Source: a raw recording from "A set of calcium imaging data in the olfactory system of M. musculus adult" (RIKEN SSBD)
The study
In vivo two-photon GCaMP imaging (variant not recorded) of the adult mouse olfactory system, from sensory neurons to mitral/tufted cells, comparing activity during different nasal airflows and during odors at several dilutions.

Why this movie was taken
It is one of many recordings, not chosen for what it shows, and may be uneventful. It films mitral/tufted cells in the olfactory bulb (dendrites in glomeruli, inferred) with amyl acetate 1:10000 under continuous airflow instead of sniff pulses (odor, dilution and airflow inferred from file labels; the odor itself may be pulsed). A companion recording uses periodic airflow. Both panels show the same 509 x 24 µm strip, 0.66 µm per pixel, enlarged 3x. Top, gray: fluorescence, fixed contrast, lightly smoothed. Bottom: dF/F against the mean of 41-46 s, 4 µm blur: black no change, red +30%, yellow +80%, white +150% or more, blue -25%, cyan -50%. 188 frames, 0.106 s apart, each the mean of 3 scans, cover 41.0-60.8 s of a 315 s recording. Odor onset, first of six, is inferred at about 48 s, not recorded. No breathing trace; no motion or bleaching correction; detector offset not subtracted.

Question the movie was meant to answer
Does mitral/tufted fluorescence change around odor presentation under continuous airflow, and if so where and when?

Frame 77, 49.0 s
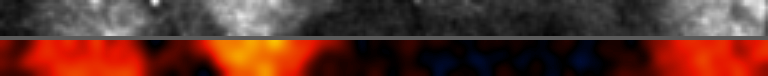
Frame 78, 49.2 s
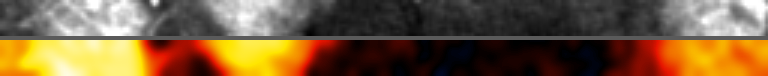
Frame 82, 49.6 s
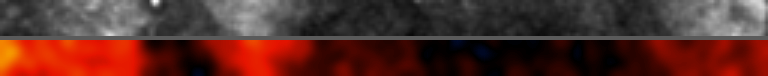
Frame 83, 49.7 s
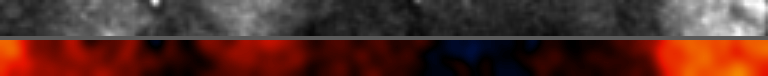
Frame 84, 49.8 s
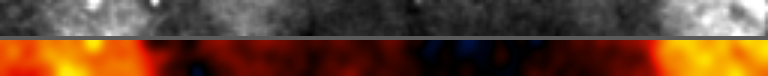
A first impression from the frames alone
One glomerulus loses more than half its response on the second burst while its neighbour responds almost fully again. Seen: the inward group reaches about 80% in the first burst but only about 35% in the second, about 0.1 s after the near tufts. The near tufts reach about 140% and then 130%. Inference: if both share the same odor pulse, general receptor adaptation or odor depletion cannot explain this. Local inhibition recruited by the first burst, or faster adaptation of one receptor type, could. This would be a history-dependent filter specific to one glomerulus, acting within 1 s.

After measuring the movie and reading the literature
One odor-responding patch weakens on its second burst
In one odor response filmed under steady airflow, one patch of output-neuron signal in the mouse smell centre fell to about 40% on its second burst while three other patches kept over 90%, but in the one companion film, under rhythmic airflow, only one patch kept its response, so the loss is not special to one patch.

What cannot be tested comes first. Each file holds one odor presentation of six, with no odor or breathing trace and no drugs, so neither the cause nor consistency within a condition can be established.

What is seen is clear. Mitral and tufted cells collect odor input in glomeruli, and in this strip four active regions fire two bursts within about a second. In 1 of 1 continuous-airflow presentation, 1 of 4 regions, the inward group, loses more than half: 78% to 33% dF/F, ratio 0.42 [0.37-0.50]. The left, right and edge regions give 0.93, 0.95 and 1.01. The gray panel gives the same ratio for the inward group. Motion is negligible, and averaging three scans could change a peak by only about 9%. Clipping lowers the left group's reading but its unclipped pixels still give 0.90. The excerpt cannot create the difference, but it does mean that one presentation stands for six.

The claim that this belongs to one glomerulus does not hold beyond that presentation. In the periodic-airflow companion, which shows the same field, the inward group again falls (0.43), but so do the left group (0.42) and the edge (0.62); 1 of 4 regions, the right one, holds, partly clipped. The inward group's second burst there is hardly above the tail of the first. So the inward group loses in 2 of 2 movies, the right holds in 2 of 2, and the left changes. Airflow or trial-to-trial variation could explain that change.

Uniform depletion is excluded in both movies because the right group is spared. Adaptation of excitatory drive that differs between glomeruli is the simplest account, but here it is inferred. Moran and colleagues reported such diversity across successive inhalations, with mitral/tufted calcium following glutamate input (PMC8059884). In their later study GABA-B block changed gain but not inhalation-linked dynamics, and glutamate-receptor block reduced adaptation (PMC8578712). Inhibition is thus possible, not shown.

A timing effect is narrower than I first stated. The inward group leads the left by 74 ms on burst 1 and lags by 58 ms on burst 2 in the main movie. In the companion the lag is within noise, so the reversal counts in 1 of 2 movies. The main movie has no airflow rhythm in its baseline, and burst spacing differs between groups, so the bursts may not be two equal doses.

The source paper was not readable. This is a real but modest instance of a known kind of behaviour.

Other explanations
1. The bursts are not two equal doses (weaker second dose, onset/offset events, or rebound): about 20%. FOR: no 0.6 s airflow rhythm in the main baseline; half-rise intervals differ, R 0.62, L 0.72, I 0.85 s. A weaker dose could spare a saturated receptor type. AGAINST: a uniform scaling of all groups is excluded by R; I also loses in the periodic movie. NEEDS: odor trace. Not available.

2. Local or lateral inhibition recruited by burst 1: about 15%, alone or mixed. FOR: sub-second timing; I is later as well as smaller on burst 2 in the main movie. AGAINST: published work found little evidence for inhibition behind suppressive MT responses, and GABA-B block changed gain, not inhalation-linked dynamics, while glutamate-receptor block reduced adaptation. NEEDS: block. Not available.

3. Saturation hides an equal loss in L and R: under 5%. AGAINST: unclipped L pixels 0.90; R, lower than I at peak 1, holds 0.95; L reports a drop from 1.31 to 0.55 in the companion. Intrinsic GCaMP saturation in R cannot be fully excluded, since baselines differ.

4. Motion, focus, bleaching, scatter or sampling: under 3%. Displacement at most 0.2 px; quiet stretch flat. Averaging three scans changes a model burst's peak by at most about 9% with sampling phase, against a 58% loss. Scatter from L would raise burst 2 of I (inference).

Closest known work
NEAREST, OPENED: PMC8059884 (Moran et al. 2021; passages). SAME: mouse bulb, two-photon, MT dendrites in glomeruli; successive inhalations of odor give facilitating, adapting and suppressive responses that vary with odor and concentration and differ between glomeruli; MT calcium tracks glutamate input. DIFFERS: inhalation-driven sampling, seconds-long presentations, averages of several presentations. LEFT AS NEW: only an instance, in which two bursts within about 1 s under a steady-flow label lose unequally, and a neighbour's loss differs between two recordings.

OPENED: PMC8578712 (passages). SAME: adaptation across inhalations in glomerulus-odor pairs. DIFFERS: pharmacology, mainly glutamate imaging, artificial inhalation.

OPENED: PMC6597857 (passages). SAME: artificial inhalation and MT calcium. DIFFERS: 0.25 Hz single inhalations chosen to minimise adaptation.

NOT OPENED: PMC3610170, PMC6397951, PMC3027679 (abstract openings only). Verhagen 2007 and Lecoq 2009 are cited in the opened papers; not opened.

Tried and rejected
WENT AGAINST MY READING
- The lead-to-lag reversal does not stand in the periodic movie: burst 1 lead 51 ms [44-61] holds, but burst 2 lag is 41 ms [-22 to 126], or 61 ms [-48 to 139] after removing the airflow rhythm. My first version said it repeated; withdrawn.
- The second burst of I in the periodic movie is barely a burst: 0.37 at the trough to 0.44, and only to 0.39 after subtracting the rhythm (amplitude 0.06). Its ratio of 0.43 (0.40 subtracted) is mostly tail and so an upper limit.
- 'I rises earliest' fails against R.
- L and edge also drop in the periodic movie (L 0.38, edge 0.60 after subtraction).
- R's hold in the periodic movie rests on clipped pixels; the unclipped ones, 1.03, are its dimmer part.

REJECTED RIVALS
- Saturation as full cause, motion and focus, repeated frames, sampling phase.
- Hidden 0.6 s rhythm in the main movie: the test finds 82-96% of pre-odor power in 1.45-1.95 Hz in the periodic movie (positive control) but 9-27% in the main movie, against 12% for a flat spectrum.

FAILED: the first registration attempt, redone.

NOT RUNNABLE: other presentations, other dilutions, sensory axons, GABA block.

